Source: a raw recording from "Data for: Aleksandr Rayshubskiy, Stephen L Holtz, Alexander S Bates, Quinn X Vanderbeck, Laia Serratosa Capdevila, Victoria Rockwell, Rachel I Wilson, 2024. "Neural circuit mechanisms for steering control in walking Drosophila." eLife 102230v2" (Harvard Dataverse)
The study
The paper concerns neural circuits for steering in walking Drosophila. This collection holds 177 two-photon trials of the central complex from four experimental and four control flies. File names suggest that puffs (presumably ATP) were meant to activate P-EN1 neurons through the channel P2X2 while E-PG compass neurons were imaged; controls lack the P-EN1 driver. All of this is inferred.

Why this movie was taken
It is control fly 01, trial 1, one recording of many, not chosen for its content. The fly is alive and inferred to be tethered on a ball; walking is not shown. Top: green is inferred GCaMP6f in E-PG neurons (brighter when calcium rises), magenta the red detector (source unknown). Bottom: green dF/F of the same field, black-red-yellow-white for 0 to 2.0, relative to each pixel's 20th percentile. The neuropil is not named; orientation and scale are unknown. 250 frames, 0.2421 s each, cover 0 to 60.5 s. Inferred puffs: 4.1, 13.5, 23.6, 30.8, 39.2, 46.3, 53.5, 54.3, 54.5 s. Each frame averages 3 volumes of 16 planes, so depths overlap; smoothed, no motion correction, so brain movement can alter dF/F.

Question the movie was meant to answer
Without the P-EN1 driver, does the green signal change over time or position, and is any change related to the puffs?

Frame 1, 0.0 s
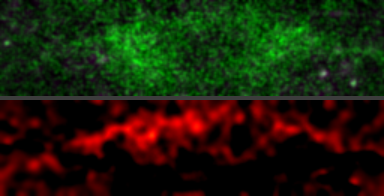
E-PG compass neurons are being read out here in a living fly, before the first inferred puff. In other work, each E-PG neuron samples one wedge of the ellipsoid body and sends axons to one glomerulus of the protocerebral bridge and to the gall (PMC5440168). Mutual excitation and broad inhibition confine activity to a "bump" that tracks heading, appearing once in the ellipsoid body and once in each half of the bridge. P-EN neurons receive that signal in the bridge and return it to the ellipsoid body displaced sideways, in opposite directions from the two bridge halves (PMC5440168), so turning pushes the bump around. ATP opening P2X2 in P-EN1 should force such a shift. This fly lacks the P-EN1 driver, so puffs should not directly excite those cells, and any bump movement should reflect the fly's own turning, drift, or side effects of the puff such as pressure.

At present, GCaMP6f is brightest in two broad patches of neuropil, one on each side, with dimmer signal curving between them around a darker centre. That fits an ellipsoid body seen obliquely better than a bridge, though the identification is tentative, and baseline brightness also reflects how much arbor and indicator lie there. dF/F is raised along a patchy, arching band with a sharp lower border. The tissue lies well off its usual position in this frame, and with that allowed for both patches are near baseline, so the band is probably displacement rather than a bump.

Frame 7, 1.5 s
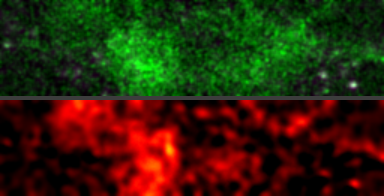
One group of E-PG neurites becomes more active on its own, more than two seconds before the first inferred puff, so ATP cannot be the cause. GCaMP6f dF/F stays modest in the stronger patch until about 0.7 s, then climbs by 1.0 to 1.2 s and remains high at 1.5 s, when its strongest part has spread to the patch's inner end and the midline is just starting to rise. A second region on its outer side rises over the same period, while the opposite patch changes little. The fly may have turned or begun to move, shifting excitation among compass neurons, but walking is not shown.

The arching band with its sharp border vanished within one frame, as small bright landmarks shifted slightly, which supports brain displacement. Those landmarks then stay nearly still, favouring calcium for the later rise, though movement in depth remains possible. The one-sided rise also fits one sector of the ellipsoid body, since a bump in the bridge should appear in both halves.

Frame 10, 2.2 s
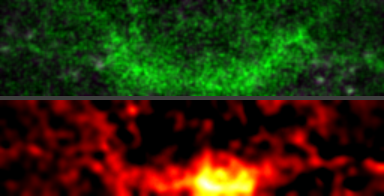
The active set of E-PG neurons changes: calcium falls in the neurites that led at 1.5 s and rises in their neighbours near the midline. GCaMP6f dF/F spreads inward at 1.7 s, peaks between the two patches by 1.9 s and is stronger still at 2.2 s, while the original patch and the region outside it fade. This looks like a bump sliding through adjacent compass neurons, as if recurrent excitation recruits the next sector while inhibition quiets the last. It happens before any puff, so a turn by the fly or spontaneous drift is the likely cause.

The landmarks hold still through 1.9 s, so the shift itself is probably calcium. By 2.2 s they have moved and dimmed, so brain displacement may add to the final peak and to the darkening above it.

A single peak crossing the midline along a continuous curved band further favours the ellipsoid body over the bridge, though the field cuts off its lower edge.

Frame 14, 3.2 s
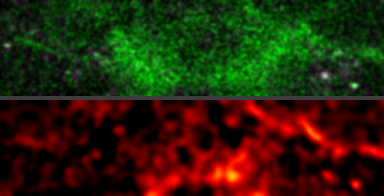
The E-PG activity stops travelling and fades in place, still before the first inferred puff. GCaMP6f dF/F stays high near the midline through 2.7 s, shifting only slightly along the band, then narrows by 2.9 s and is much weaker at 3.2 s. Losing about half of the signal within half a second fits GCaMP6f's decay after firing drops. No neighbouring sector in view becomes comparably active, so the bump probably weakened or slid past the cropped edge. In other work, bump amplitude varies with turning speed (PMC5440168), so the fly may have slowed its turn, though walking is not shown.

The peak outlasted a landmark shift between 2.4 and 2.7 s, which supports calcium as its source. The darkening above it largely filled in over that time, so it was probably displacement.

By 3.2 s thin streaks outline one patch's outer border and nearby neurites, with the landmarks again off their usual position. These are probably displaced tissue edges rather than newly active neurons. The fall itself survives when the sideways shift is allowed for, so it is probably a real drop in calcium.

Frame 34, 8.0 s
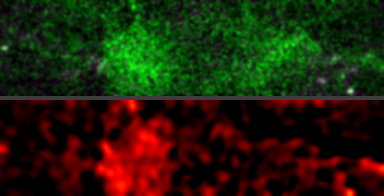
One group of E-PG neurites becomes active again after a quiet spell, in fits rather than by steady build-up. Calcium near the midline was already falling before the first inferred puff at 4.1 s. At 4.9 s there is only a weak, patchy GCaMP6f rise in the patch across the midline from the streaked border seen at 3.2 s. A second faint rise comes at 6.1 to 6.3 s, but the patch is back at baseline by 6.8 to 7.1 s. It then rises from 7.3 s and is moderately active throughout by 8.0 s, while the opposite patch stays low.

The delay of more than three seconds argues against a direct puff response, as expected without the P-EN1 driver, and no strong response appears in the first second after the puff. The bump was probably re-forming in a new sector, or re-entering from beyond the cropped edge, as the fly turned or became active.

The border streaks vanish and return as landmarks shift, supporting displacement. Landmarks also jump at 8.0 s, which may exaggerate the final step, but the patch's whole interior brightens and the rise persists when the sideways shift is allowed for, so calcium is the likelier main source.

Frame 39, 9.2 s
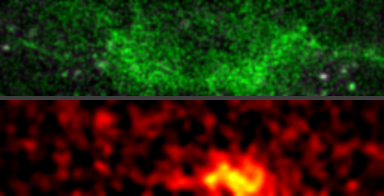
The E-PG population hands activity from one sector to another, with no inferred puff since 4.1 s, so this switch is probably the compass network's own dynamics or a turn by the fly. Calcium in the patch active at 8.0 s falls through 8.3 and 8.5 s and is near background by 8.7 s. Neurites just across the midline then begin to rise at 9.0 s, and by 9.2 s they form a compact peak, the strongest of this interval, in the inner part of the opposite side.

At 8.7 s no sector in view is clearly active, so this is less smooth than the slide at 2.2 s. The bump may have weakened and re-formed, with inhibition keeping only one sector active, or it may have passed beyond the cropped edge, which the new peak touches.

The landmarks shift by 8.3 s while the first patch stays raised, supporting calcium there. They then hold nearly still from 8.5 to 9.2 s, so the new peak is also probably calcium, though slight movement in depth remains possible.

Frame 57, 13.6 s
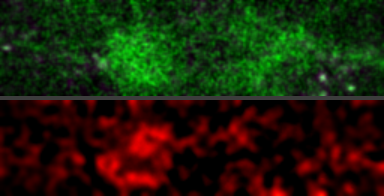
The compass network's midline bump peaks, then shifts back into the inner end of the patch active at 8.0 s before it fades. GCaMP6f dF/F is strongest at 9.5 to 9.7 s while that patch is dark. From 10.0 s the midline falls as the patch's inner end rises, and by 10.4 s a low band spans both. This overlap looks like a weakening bump sliding back the way it came. By 11.4 s both are near background. At 12.1 s the patch is briefly low throughout, probably from weakened or inhibited firing, though a change in depth could contribute. No sector in view is clearly active at 12.9 s, so the bump had either collapsed or passed beyond the cropped edge.

By 13.6 s the patch is weakly to moderately raised, just after the inferred 13.5 s puff. The rise could have begun before the puff, and the same patch became active at 8.0 s with no recent puff, so spontaneous re-formation remains plausible. Landmarks are still returning from a jump at 13.4 s, so pressure or motion may contribute, but the patch's broad brightening favours calcium. The streaks at 10.7 s are probably displaced edges.

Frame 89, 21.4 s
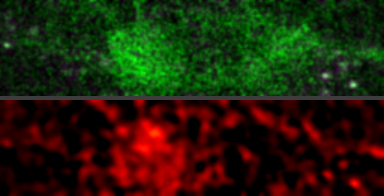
The compass network's brief activity in the recurring patch dies out, a new bump appears at the midline, and about five seconds after that fades the patch becomes active again. The 13.6 s rise is gone by 14.1 s, when no sector stands out. E-PG neurites at and just beyond the midline rise at 14.3 s and form a clear peak by 14.6 s. By 14.8 to 15.3 s GCaMP6f dF/F also spans the patch's inner end, so the bump broadens backward rather than sliding forward. Its midline part lasts to about 16.3 s, and by 17.5 s no sector in view stands out. The midline rise begins about 0.8 s after the 13.5 s puff. A puff effect cannot be excluded, but midline bumps also formed at 2.2 s, before any puff, and at 9.2 s, long after one, so a turn or drift explains it as well.

Landmarks are displaced at 14.6 to 14.8 s, but they are back by 15.3 s while the broad band persists, which supports calcium.

The patch is rather dark at 20.2 s, then rises from 20.9 s and is active throughout at 21.4 s, nearly eight seconds after one puff and two before the next. Landmarks sit close to their 17.5 s positions, when the patch was dim, so this is probably calcium and spontaneous re-formation.

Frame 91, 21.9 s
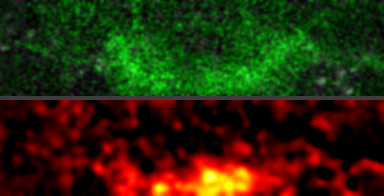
The compass network's activity slides quickly from the patch active at 21.4 s into neighbouring E-PG neurites at the midline. By 21.6 s GCaMP6f dF/F bridges the patch's inner end and the midline, with the old patch still partly raised. By 21.9 s the strongest activity lies at the midline and just beyond it, while the outer part of the patch has faded. This overlap favours a bump travelling through adjacent sectors over one collapsing and re-forming. The last inferred puff was over eight seconds ago and the next is 1.7 s away, so a turn or spontaneous drift is more likely.

Landmarks barely move through 21.6 s, supporting calcium for the first spread. By 21.9 s they have shifted toward the cropped edge and dimmed, so displacement may add to the peak and to the darkening above it, but the handover remains when the sideways shift is allowed for. Brain motion also accompanied the 2.2 s slide, but a jump of similar size at 8.0 s came without one, so the coincidence need not mean that turning moves the brain. The two patches now join in a continuous curved band, again consistent with the ellipsoid body.

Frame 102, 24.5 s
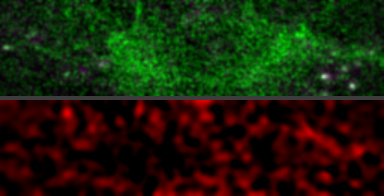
The compass network completes its slide, briefly spreads back into the recurring patch, then loses its bump. By 22.4 s GCaMP6f dF/F is a compact peak just beyond the midline and the old patch has gone dark, so activity has been fully handed to neighbouring E-PG neurites. The patch's inner end rises again at 22.8 s and at 23.1 s is as strong as the weakening midline, one broad band over both sectors. By 23.6 s the patch has faded and only moderate midline signal remains. The bump probably swung back toward its previous sector while losing strength, perhaps as the fly reversed or slowed its turn.

The inferred 23.6 s puff finds only this moderate activity at and beyond the midline. It holds at about the same level to 24.3 s and is near background by 24.5 s, with no clear new rise or shift, as expected without the P-EN1 driver. The decay began before the puff, so the puff did not start it.

Landmarks have largely moved back by 22.4 s while the peak persists, strengthening the calcium reading of the 21.9 s slide. They barely move afterward, so the brief return and the fading are probably calcium too.

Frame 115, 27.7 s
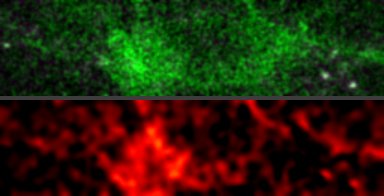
The compass network stays quiet for about two seconds, then E-PG neurites in one patch become active again, apparently the same patch as at 8.0, 13.6 and 21.4 s. GCaMP6f dF/F there is unusually low from 25.0 to 26.7 s, modest by 27.2 s, and high across most of the patch by 27.7 s, while the opposite patch gains only thin streaks. Low signal also preceded the rises at 13.6 and 21.4 s, so these neurons probably fire less, perhaps under inhibition, until the bump re-forms or re-enters from beyond the cropped edge.

The rise starts more than three seconds after the 23.6 s puff. That resembles the delay before 8.0 s, but the 13.6 and 21.4 s rises had very different delays, so spontaneous dynamics or a turn remain likelier than a direct response.

Landmarks sit almost where they did at 26.2 s, when this patch was dark, which supports calcium. The opposite patch's streaks are probably displaced edges, so slight movement in depth remains possible.

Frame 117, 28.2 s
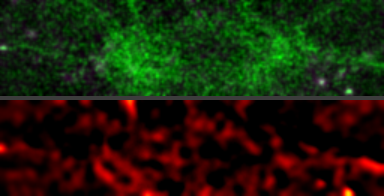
The compass network's newly active sector does not hold. E-PG neurites in the patch that rose at 27.7 s weaken by 27.9 s, with GCaMP6f dF/F strongest at the outer end beside the cropped edge, and by 28.2 s the patch is near baseline with only scattered signal. After the 21.4 s rise, activity moved to the midline. Here neither the midline nor the opposite patch takes over, so the bump probably weakened before stabilising, or left past the cropped edge. No inferred puff falls between 23.6 and 30.8 s, so a puff did not end it.

Landmarks drift toward the cropped edge throughout, which probably draws the streaks on the patch's outer border. Allowing for that sideways shift, the patch still falls from about 0.4 to 0.05 within half a second, and the opposite patch's GCaMP6f does not dim comparably, so a real calcium drop is likely. Movement in depth could still exaggerate it.

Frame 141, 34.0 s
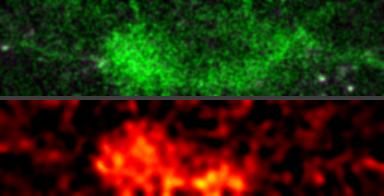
The compass network's recurring sector becomes active twice, with a quiet spell between. E-PG neurites in the patch return from 28.7 s and stay raised until about 30.4 s, as strongly as at 27.7 s and for longer, with the activity drawn toward the patch's outer part by 30.1 s. The patch stays bright at 29.6 s through a landmark jump as large as the one at 28.2 s, so sideways displacement alone does not erase its signal and the 28.2 s dip was probably a real lapse.

The patch is weakening from 30.4 s, before the inferred 30.8 s puff, so the puff did not start the fade. By 33.0 s it is unusually dark, probably from low or inhibited firing. At 33.8 s the patch and the midline rise together, and at 34.0 s GCaMP6f dF/F is strong throughout both, so the bump has probably re-formed broadly rather than slid. Landmarks lie close to their 33.0 s positions, which favours calcium.

This delay of about 3 s resembles those before 8.0 and 27.7 s, so an indirect puff effect remains possible. The 21.4 s rise did not share that timing, and spontaneous cycling or turning could explain all of them.

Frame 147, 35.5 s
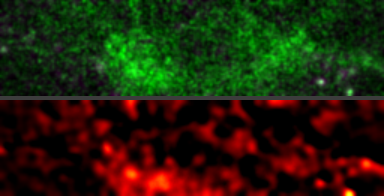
The compass network narrows its broad bump toward the midline, then loses strength before completing a handover. E-PG neurites in the outer part of the patch fade first, from 34.3 s, and by 34.7 to 35.0 s GCaMP6f dF/F is concentrated at the patch's inner end and the midline. The midline peak barely advances meanwhile, so the trailing side withdraws while the leading side stays put. Inhibition may be sharpening a broad bump, or a slow turn may be shifting its centre slightly.

Landmarks are nearly still through 35.0 s, so this withdrawal is probably calcium. They then jump toward the cropped edge at 35.2 s as the activity flattens into a low band, and by 35.5 s only the patch's inner end stays moderately raised. That final drop is less secure, since active tissue may have left the field, and the opposite side's streaks are probably displaced edges.

No inferred puff falls between 30.8 and 39.2 s, so none triggered the narrowing directly.

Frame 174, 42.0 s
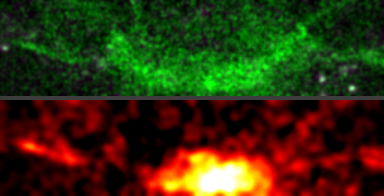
The compass network stays mostly quiet for several seconds, then E-PG neurites at the midline and just beyond it become strongly active. The residue from 35.5 s has faded by 36.4 s, and the recurring patch is unusually dark at 38.5 to 38.9 s. A weak, broad rise appears there at 39.1 to 39.6 s, around the inferred 39.2 s puff, and is gone by 39.8 s. It is faintly present at 39.1 s, so its order relative to the puff is unclear, and brief flickers of similar size occurred at 6.1 and 13.6 s. Weak, patchy signal returns to the patch at 40.8 s. By 41.3 s GCaMP6f dF/F is clearly raised at the midline and the patch's inner end, and by 42.0 s it reaches the top of its scale at the midline, so the bump probably grew there over less than a second.

Landmarks lie almost where they did at 38.9 s, which favours calcium. A thin lateral neurite brightens with the bump from 41.8 s and stays bright while the landmarks return, so it probably carries calcium in outgoing axons of the active cells, perhaps toward the gall, where E-PG neurons are known to project (PMC5440168).

The midline rise starts about 2 s after the puff, unlike the roughly 3 s delays after three earlier puffs and in a different sector, which weakens a fixed indirect response.

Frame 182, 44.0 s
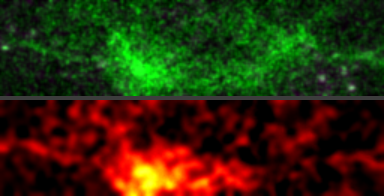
The compass network's bump now travels back from the midline into the recurring patch, as weaker bumps did at 10.4 and 23.1 s, but this time the patch takes over fully. E-PG neurites at the midline hold their peak to about 42.3 s, then weaken by 43.0 s. By 43.2 s GCaMP6f dF/F begins extending into the patch's inner end. By 43.7 s one band spans both sectors, and by 44.0 s the patch leads with only a fading tail at the midline. This overlap favours a continuous slide.

Movement in both directions weakens a fixed one-way cycle and fits a fly turning either way. In other work, mirrored P-EN populations push the bump in opposite directions, and this control still has its own P-EN neurons. No inferred puff falls between 39.2 and 46.3 s.

Landmarks jump strongly at 43.5 s and are back near their 42.0 s positions by 44.0 s. The handover survives when this shift is allowed for and remains after the return, so it is probably calcium. The lateral neurite fades along with the midline bump, as expected if it belongs to the same cells.

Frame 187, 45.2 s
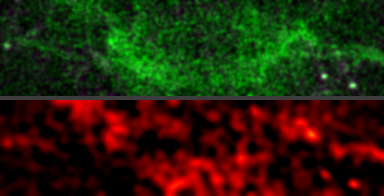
The compass network's bump stops travelling, then collapses in place. E-PG neurites at the recurring patch's inner end stay strongly active through 44.5 s as the midline tail shrinks, but the peak goes no further outward, so the slide begun at 43.2 s has stalled. GCaMP6f dF/F then weakens at 44.7 and 44.9 s, leaving only a low band from the inner end to the midline by 45.2 s. No sector in view takes over, which favours lost excitation over another handover, as at 3.2 s. The fly may have finished turning and then slowed.

Landmarks shift slightly by 44.2 s but hold nearly still during the fade, so it is probably a real fall in calcium, at a rate compatible with GCaMP6f's decay. The small rise at the patch's outer tip and the later streaks along both patches are probably tissue edges moving in depth, which may exaggerate the last step.

The collapse falls almost six seconds after one inferred puff and before the next at 46.3 s, so neither explains it directly.

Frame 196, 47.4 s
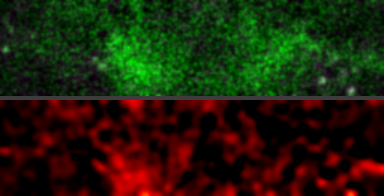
The compass network's weak bump lingers, disappears, and may briefly stir in the recurring patch. After the 45.2 s collapse, E-PG neurites from the patch's inner end to the midline keep a low GCaMP6f signal along the cropped edge, with brighter pockets at 45.9 s. That signal is already weaker at 46.2 s, before the inferred 46.3 s puff, and no sector stands out by 46.7 s. The puff therefore did not start the fade, and nothing suggests a prompt excitation. Landmarks are nearly still from 45.9 to 46.7 s, so calcium probably fell.

The recurring patch shows scattered signal at 47.1 s and a weak, broad rise by 47.4 s, about 1.1 s after the puff. Landmarks stay put through 47.1 s but then jump toward the cropped edge, and streaks appear along a lateral neurite. Allowing for the sideways shift, the patch is still only about 0.2 above baseline, so this is at most a faint flicker like those at 6.1 and 39.4 s. Spontaneous firing, a turn, or puff-related movement all remain possible.

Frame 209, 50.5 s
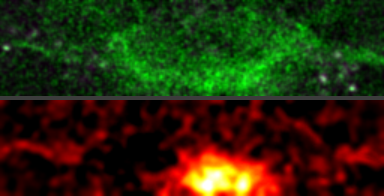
The compass network rebuilds low, broad activity, then concentrates it abruptly in E-PG neurites at and just beyond the midline. The 47.4 s flicker is gone by 47.6 to 47.9 s. From 48.4 s GCaMP6f dF/F rises in the recurring patch's inner end and, more faintly, at the midline, and by 49.1 s this is a clear band along the cropped edge. The rise began before a landmark jump at 49.1 s and stays after the landmarks return at 49.6 s, which supports calcium.

The patch is still moderately raised at 50.1 s, then drops by 50.3 s, when only weak midline signal is left. By 50.5 s dF/F reaches the top of its scale at the midline while the patch is dark. Such a switch within about 0.4 s fits a fast turn moving the bump, with inhibition silencing the old sector. The midline was already weakly active beside the patch, so the switch need not be a jump between separate sectors. Landmarks barely move, favouring calcium, and a lateral neurite brightens with the peak, as at 42.0 s, probably as outgoing axons of the active cells.

The low rise starts about 2 s after the 46.3 s puff and the switch about four seconds after it, both too late for a direct response. An indirect effect remains possible, but similar moves occurred without a recent puff.

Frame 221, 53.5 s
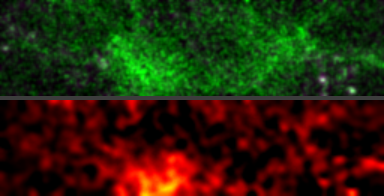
The compass network strengthens its midline bump, then moves it back into the recurring patch. E-PG neurites at and beyond the midline broaden into the strongest activity of recent intervals, exceeding the GCaMP6f dF/F scale from 51.0 to 52.0 s while the recurring patch stays dark, as expected if strong local excitation drives broad inhibition. The outer tip of the opposite patch and the lateral neurite beyond it rise and fall with the bump, the tip peaking at 52.0 s while the landmarks are still. They probably contain outgoing neurites of the same active cells.

The bump weakens by 52.5 s. At 53.0 s a low band spans the midline and the recurring patch's inner part, and by 53.5 s that patch leads. This shared stage favours a slide back from the midline, as at 43.7 s.

Landmarks stay nearly still from 51.5 to 53.0 s, so the handover is probably calcium; a shift toward the cropped edge may inflate its last step. The move was under way before the inferred 53.5 s puff, so that puff did not start it.

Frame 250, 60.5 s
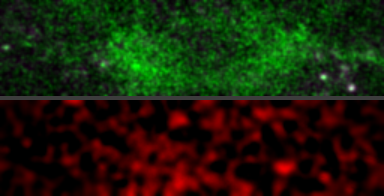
The compass network loses its bump soon after the handover and keeps only weak, shifting activity to the end of the recording. E-PG neurites in the recurring patch fall from moderately active at 53.5 s to a low level by 54.7 s, with no neighbouring sector taking over, so the bump probably collapsed or left past the cropped edge. The inferred puffs at 53.5, 54.3 and 54.5 s fall within this drop, so a puff-related contribution cannot be excluded. Landmarks also move back, so displacement may have inflated the starting level.

No prompt excitation follows the puffs, as expected without the P-EN1 driver. GCaMP6f dF/F then shows several weak rises, none near the strength of 42.0 or 51.0 s: in the patch at about 55.4 s, near the midline at 56.6 s, in the patch's inner end at 58.3 to 58.6 s, and toward the midline at 59.3 to 59.5 s before fading by 60.5 s. Landmarks move at 55.4 s, but they hold near their usual positions at 56.6, 58.6 and 59.5 s, and the next large jump, at 59.8 s, comes after the last rise. These are therefore probably faint calcium, a weak bump still drifting between the same two sectors. Low amplitude with little sustained activity perhaps reflects a fly turning little or standing still.

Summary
E-PG compass neurons probably hold one local bump of activity, kept together by excitation between neighbours and broad inhibition. In other work, P-EN neurons move that bump as the fly turns (PMC5440168). Here GCaMP6f reports repeated cycles of bump formation, movement and collapse, mainly between one recurring patch and the midline. Before any inferred puff, activity rose by 1.5 s, slid to the midline by 2.2 s and faded by 3.2 s. The recurring patch became active at 8.0, 21.4, 27.7, 28.7–30.4 and 34.0 s, and flickered weakly at 6.1, 13.6 and 39.4 s. Activity moved to or formed at the midline at 9.2, 14.3, 21.9, 41.3–42.0 and 50.5 s. It spread back toward the patch at 10.4, 23.1, 43.5–44.0 and 53.0–53.5 s, so the bump travels both ways. Lateral neurites brightened with the largest midline bumps, probably as outgoing axons of the active cells. After 54.7 s only weak rises alternated between the same two sectors. The curved band around a darker centre suggests ellipsoid body, but this is tentative, and the cropped edge could hide part of the cycle.

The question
Yes, the green signal changes over both time and position without the driver: compare 9.2, 29.2, 44.0 and 60.5 s. No consistent relation to the puffs is seen. Large movements occurred before any puff (1.5–2.2 s) or long after one (21.4–21.9 s), and activity simply faded around 23.6–24.5 s. Rises followed puffs after very different delays, about 0.8 s (14.3 s), 2 s (41.3 and 48.4 s) or 3 s and more (8.0, 27.7, 34.0 s). Averaged over all puffs, dF/F two to four seconds later is no higher than at randomly chosen times. In one experimental fly of the same collection (fly 17, trial 17), each of four puffs was followed within about a second by a strong local rise that then crossed to the other side; nothing so regular happens here. A control trial with no puff logged (fly 02, trial 11) shows similar spontaneous alternation between two sides. The flickers at 13.6 and 39.4 s, the midline rise at 14.3 s and the fall after 53.5 s remain ambiguous. With inferred puff times, unseen walking and one trial, a subtle effect cannot be excluded.

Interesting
1. The recurring patch is often unusually dark before it becomes active (25.0–26.7, 33.0 s) and while the midline bump is strongest (51.0–52.0 s). Inhibition may silence it, or the bump may lie outside the field in the earlier cases. Confidence is moderate for the dark spells, low for the cause. Imaging the whole neuropil while silencing candidate inhibitory neurons, such as Δ7 cells, would test this.

2. The bump sometimes moves through overlapping sectors (21.6, 43.7 s) and sometimes collapses without a visible successor (3.2, 45.2 s). Turning may drive the first and falling activity the second. Confidence is moderate for the slides, low for the behaviour. Aligning full-field imaging with ball rotation and speed would separate them.

3. The brain is displaced in repeated pulses, often 1.5 to 1.9 s apart, in quiet and active periods alike. Some coincide with transitions (2.2, 21.9 s), but across the recording the size of the displacement does not clearly track how fast the activity changes, and the main handovers survive when sideways shift is allowed for. A body rhythm, such as gut or muscle pumping, may cause the pulses. Confidence is high for the pulses, low for their source. Adding a calcium-insensitive label to E-PG neurons, correcting motion in three dimensions and recording the body would test it.

